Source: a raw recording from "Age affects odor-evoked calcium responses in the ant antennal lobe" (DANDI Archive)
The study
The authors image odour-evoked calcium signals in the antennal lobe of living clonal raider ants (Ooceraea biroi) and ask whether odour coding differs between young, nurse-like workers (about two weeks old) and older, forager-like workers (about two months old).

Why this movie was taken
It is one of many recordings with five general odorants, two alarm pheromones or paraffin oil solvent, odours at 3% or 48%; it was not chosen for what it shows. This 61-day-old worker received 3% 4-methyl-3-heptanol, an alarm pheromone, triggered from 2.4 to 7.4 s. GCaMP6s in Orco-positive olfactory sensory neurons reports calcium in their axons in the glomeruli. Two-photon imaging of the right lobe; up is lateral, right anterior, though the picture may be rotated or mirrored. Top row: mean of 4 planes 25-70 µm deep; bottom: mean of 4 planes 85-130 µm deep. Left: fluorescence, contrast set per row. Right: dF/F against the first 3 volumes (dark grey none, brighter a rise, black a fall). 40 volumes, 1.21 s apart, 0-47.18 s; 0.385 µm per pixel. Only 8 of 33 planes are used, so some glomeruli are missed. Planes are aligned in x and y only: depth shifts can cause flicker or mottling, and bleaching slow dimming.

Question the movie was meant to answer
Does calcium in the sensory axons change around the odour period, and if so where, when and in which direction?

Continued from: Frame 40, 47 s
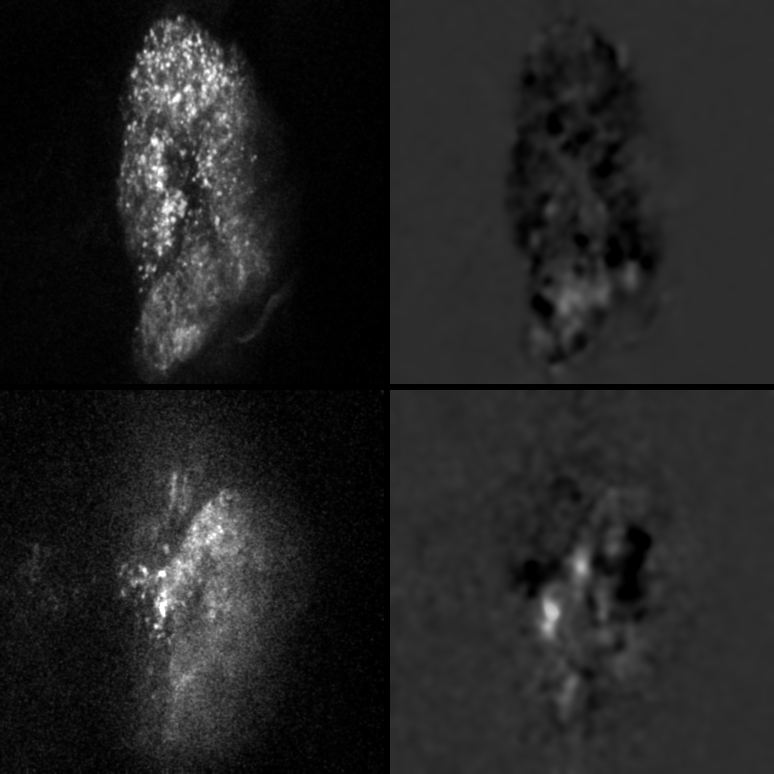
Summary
Odour binding to Orco-containing receptors depolarises antennal sensory neurons. Calcium then enters their axon terminals in the antennal lobe glomeruli and drives transmitter release, and GCaMP6s reports this presynaptic step. At 0 s the axons were at rest, with nearly flat dF/F. During the scheduled odour (2.4-7.4 s), one weak, rounded rise appeared near the lateral end of the deep neuropil at about 4 s, reached about 13% at 4.8 s and largely faded by 6-7 s. A shallow anterior-medial patch rose as much at 4.8 s and reversed one volume later. Both depths dimmed by about 6% overall by 8.5 s. The deep lateral site rose again, nearly as high, at 13-15 s.

Later changes look mostly like the lobe moving in depth. At 12 s, shallow terminals fell and rose at unrelated sites while a process outside the lobe changed. Deep terminals entered the planes at 21-24 s, left by 30 s and returned by 34 s. A compact rise beside the deep cluster, the largest of the movie, jumped to about 55% at 34 s and 80% at 35 s and lasted to the end. The whole deep neuropil brightened by about 10% between 35 and 36 s, and the medial end of the shallow lobe followed at 38 s.

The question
The movie answers this only partly. The sampled sensory axons showed no strong, sustained calcium change tied to the odour. The best candidate is the brief deep lateral rise at about 4-5 s, but the same site rose again 6-7 s after the odour was due to end. In another 3% 4-methyl-3-heptanol trial of this ant, roughly the same deep site was slightly below baseline in those volumes, while the shallow anterior-medial site rose by about 10%, beginning in the volume around the trigger. So the deep rise did not repeat; the shallow one did, but started too early to be a clear response. The comparison is approximate, because the lobe lay differently in the field, and no solvent trial was compared.

The falls are poor evidence for inhibition: the medial-margin fall began around the trigger, broad dimming is also seen in this ant's other trials, and the larger local falls came after the odour and were reversible. The compact deep rises at 34-47 s are too late to count as a direct response. 4-Methyl-3-heptanol alone evokes alarm behaviour in this species [PMC9941220], so some sensory neurons must detect it at effective doses. Female ants have about 270-500 glomeruli [PMC11160473], and those responding may lie outside the 8 planes used, so a complete lack of response is not shown.

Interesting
The deep lateral rise at 4-5 s could be one glomerulus responding weakly and adapting or being inhibited presynaptically. Confidence is low, and its return at 13-15 s lowers it further. Repeated trials at 3% and 48%, with solvent controls and all 33 planes, would show whether the same glomerulus responds reliably.

The compact rise medial to the deep cluster held at about 75-80% from 35 to 47 s, while nearby structures came and went. It could be sustained spontaneous calcium entry into a few axons, but bright terminals drifting into plane are more likely, because it appeared with the largest deep rearrangement of the recording. Large, lasting local rises also occur in other trials, including one with 4-methyl-3-heptanone in this ant. Confidence in activity is low. Co-expressing a calcium-insensitive fluorophore and tracking the spot in depth would separate the two.

The lobe appears to shift in episodes, including at 11-12, 21-24 and 33-36 s. Confidence in movement is moderate to high, but its cause is unknown; antennal or mouthpart muscles, gut movement or haemolymph pumping are guesses. Filming the body during odour and solvent trials, with volumetric motion tracking, would identify the source and show whether alarm pheromone provokes it.

